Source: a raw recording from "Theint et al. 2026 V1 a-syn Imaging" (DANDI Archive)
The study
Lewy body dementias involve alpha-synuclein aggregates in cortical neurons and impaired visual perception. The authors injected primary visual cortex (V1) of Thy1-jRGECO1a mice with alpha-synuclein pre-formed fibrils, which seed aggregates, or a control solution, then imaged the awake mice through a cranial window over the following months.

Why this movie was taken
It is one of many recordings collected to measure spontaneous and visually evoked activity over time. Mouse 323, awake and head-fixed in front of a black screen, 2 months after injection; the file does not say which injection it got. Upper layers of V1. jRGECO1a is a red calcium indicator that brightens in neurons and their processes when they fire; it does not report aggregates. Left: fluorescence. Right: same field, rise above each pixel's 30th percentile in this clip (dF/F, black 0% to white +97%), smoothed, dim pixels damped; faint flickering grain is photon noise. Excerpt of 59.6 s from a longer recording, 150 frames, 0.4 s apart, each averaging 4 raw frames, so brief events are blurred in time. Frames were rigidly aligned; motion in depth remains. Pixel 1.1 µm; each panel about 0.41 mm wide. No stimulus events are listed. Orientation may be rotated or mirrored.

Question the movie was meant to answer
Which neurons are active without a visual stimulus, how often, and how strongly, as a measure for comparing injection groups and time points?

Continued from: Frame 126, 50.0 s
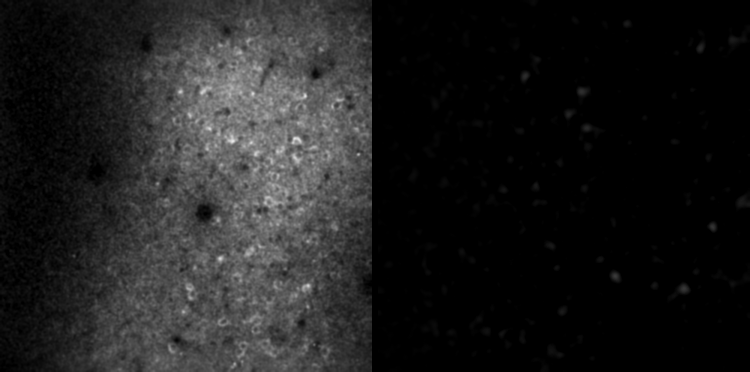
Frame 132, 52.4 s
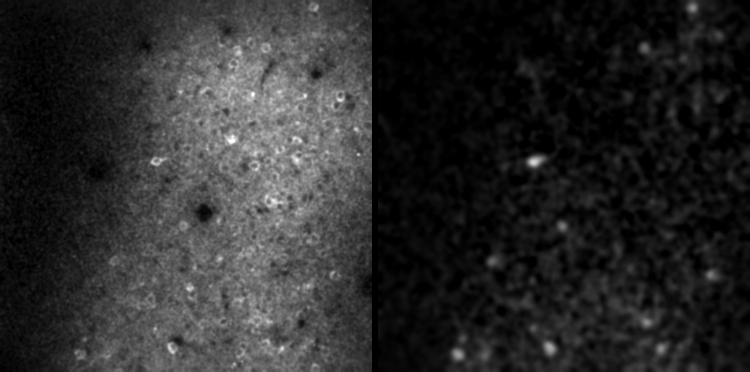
The V1 network comes out of its deep lull with a few neurons firing before shared drive returns. Neuropil is still at baseline at 50.8 s, when two lower neurons peak together. One, a small solid cell below the round vessel, was already visible in the lull and slightly raised at 50.4 s; it then fades to 33% and 16% by 51.6 s, again showing that local firing need not wait for a neuropil rise.

Neuropil is weakly raised across the labelled tissue by 51.2 s, dips at 52.0 s and is renewed by 52.4 s, mainly among the lower cells, so synaptic input probably returns unevenly. The best evidence for firing during this wave is a mid-field neuron: a ring throughout the lull, it fills by 51.2 s, peaks at 51.6 s at 57% and is a ring again, with little dF/F, by 52.4 s. A neuron just below the round vessel peaks in the same frame.

The strongest neuron at 52.4 s, by the poorly lit flank, rises from 5% to 68% within one step as the drive returns, probably a burst starting, and lower-edge cells brighten with it. The persistently bright soma recovers to its full, solid shape, back at its usual level.

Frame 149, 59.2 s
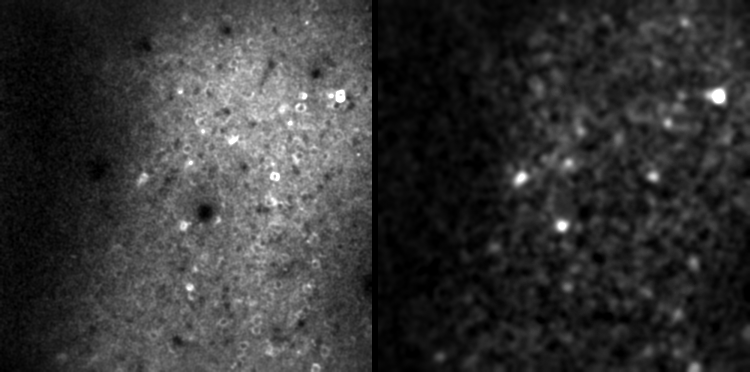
The V1 network falls into another lull, fires sparsely, and then enters one of its strongest waves of shared drive. From 53.6 to 54.8 s neuropil is near baseline. The small lower neuron below the round vessel is strong at 53.6 s and fades unevenly through 56.0 s while other cells keep their shape and place. A decline lasting two seconds is far slower than clearance, so its firing probably tapered off. A neuron a little way from the large round vessel is bright at 54.8 s, dips, is bright again at 55.6 s and is a faint ring by 56.0 s, two short bursts as the lull ends.

Shared drive returns moderately at 56.8-57.6 s, eases at 58.0 s and jumps at 59.2 s to about 17% across the tissue, with some seventeen raised somata, perhaps with arousal or movement. The best evidence for firing then is the upper neuron near the better-lit flank: an outlined ring for most of the interval, it becomes a filled soma at the display maximum. Neurons by the poorly lit flank and just below the round vessel go from near baseline to over 90% in the same step. Vessels and nuclei hold their pattern, so these are probably simultaneous bursts.

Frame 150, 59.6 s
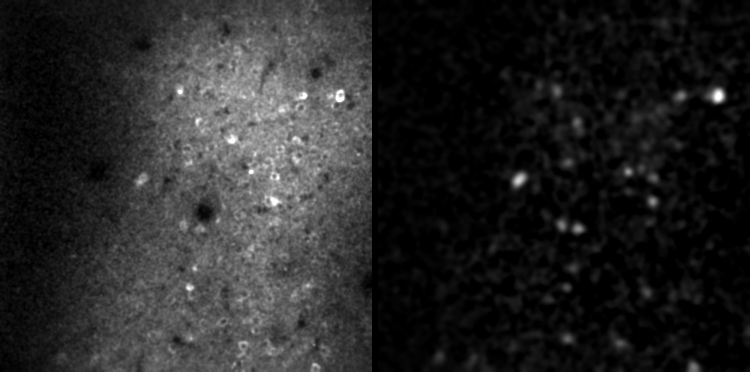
The wave of shared drive collapses within this last step, leaving a handful of pyramidal neurons strongly active. Neuropil signal falls from a field-wide rise to under a third of its level, as expected if synaptic input is withdrawn and calcium clears at this indicator's pace; the vessels and nuclei show no matching change of plane. Many somata are still weakly raised, as decay after a shared burst should leave them. The persistently bright soma still shows little dF/F.

The far-flank upper neuron keeps nearly all its signal, 92% against a clipped maximum, as its filled soma opens into a ring. Clearance alone would have removed more than half, so it probably goes on firing after the wave, though its true peak is hidden by the display limit. The neuron by the poorly lit flank keeps 61% of baseline rise, again more than simple decay would leave. By contrast, the neuron below the round vessel falls from 95% to 38%, as expected if it stopped, while a neighbour rises to 44% and may be starting to fire. A mid-field neuron, already a faint ring, fills and brightens modestly, possibly beginning to fire, and a small bright spot appears nearby.

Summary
In upper-layer V1, pyramidal neurons exchange recurrent input and receive thalamic and arousal-related drive; spikes admit calcium, which brightens jRGECO1a and is then cleared, in comparable mice with a half-time of only 0.11-0.18 s (PMC6181368). Without a listed stimulus, this network alternated between lulls and short episodes of shared neuropil signal, often only a second or two apart. Neuropil rose around 2.8, 5.6, 10.4-11.6, 13.2-13.6, 15.6-19.6, 24.8-25.2, 28.0-28.8, 30.0-30.4, 33.6, 36.8, 42.0, 48.0, 49.2 and 59.2 s, most strongly at 10.4 and 59.2 s, and activity nearly vanished around 3.6, 12.8, 20.8, 35.6-36.0, 38.4-38.8, 45.2 and 50.0-50.8 s. Typically about six somata stood out at once, from none in the deepest lulls to twenty-three at 10.4 s, with changing membership; their number rose and fell with the neuropil (correlation 0.73). Some cells fired during lulls, as at 38.8, 50.8 and 53.6 s, so local firing did not require a visible neuropil rise.

Cells that appear or vanish within one 0.4 s step are mostly explained by firing: events kept a median of 46% of their peak after 0.4 s, and similar fast falls occur in a recording with a steadier plane. Vessels and dark nuclei stayed in register, with modest shifts at 10.8-12.0 s and near 18.4 s. Resting cells changed only about half as much as the haze, which argues against optical dimming alone, though some contribution remains possible. The network showed no clear trend over the minute. Arousal or movement could drive the waves, but neither was recorded.

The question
Partly. The movie identifies active neurons and shows that strong activity is sparse and intermittent. About half of 190 sites that brightened exceeded 50% dF/F at least once, giving roughly 200 such events in the minute. The best cases are the ring near the better-lit flank (bursts at 4.8, 13.6, 14.8, 42.0 and 59.2 s), the small soma near the poorly lit flank (0.4-2.0, 6.0-7.2, 29.6-30.4 and 39.6 s), the neuron beside the large round vessel (15.6-16.8 and 18.0-18.8 s), the upper neuron (32.8 s) and the mid-field neuron (51.6 s). The strongest signals reach the display limit of +97%, so their true size is unknown. These are rough values: neuropil is not subtracted, 0.4 s averaging hides brief events, small focus changes remain, and dF/F does not count spikes. One mouse with unknown injection cannot compare groups or time points.

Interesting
The largest wave (10.4 s) was followed by the clearest small depth shift, but the waves at 5.6 and 59.2 s had none. Movement may accompany some waves and not others. I am fairly sure of the dissociation, unsure of cause. Pupil and locomotion tracking with a calcium-insensitive reference fluorophore would test it.

Neurons seem to differ in coupling to population drive. The ring near the better-lit flank bursts in several broad waves, whereas a small solid neuron below the round vessel fires in lulls (20.8, 31.2, 38.8, 50.8, 53.6 s) and has the lowest correlation with neuropil of all 190 sites (-0.11, median 0.50). It is uncoupled rather than reliably opposed, since time-shifted data give values this low about one time in six. Longer recordings with neuropil subtracted could test this, and whether it is a different cell type.

One soma stays bright with mostly modest dF/F, yet rises clearly at 8.4, 10.0, 15.2 and 56.8 s and dims in the lulls at 20.8, 36.0, 38.8 and 50.0 s. It looks irregular when dim and filled when bright. Frequent firing over a high baseline fits best; jRGECO1a also accumulates in lysosomes, which raises baseline and lowers dF/F (PMC4846379). Targeted electrical recording, depth stacks and later histology, including aggregate staining, could separate these.

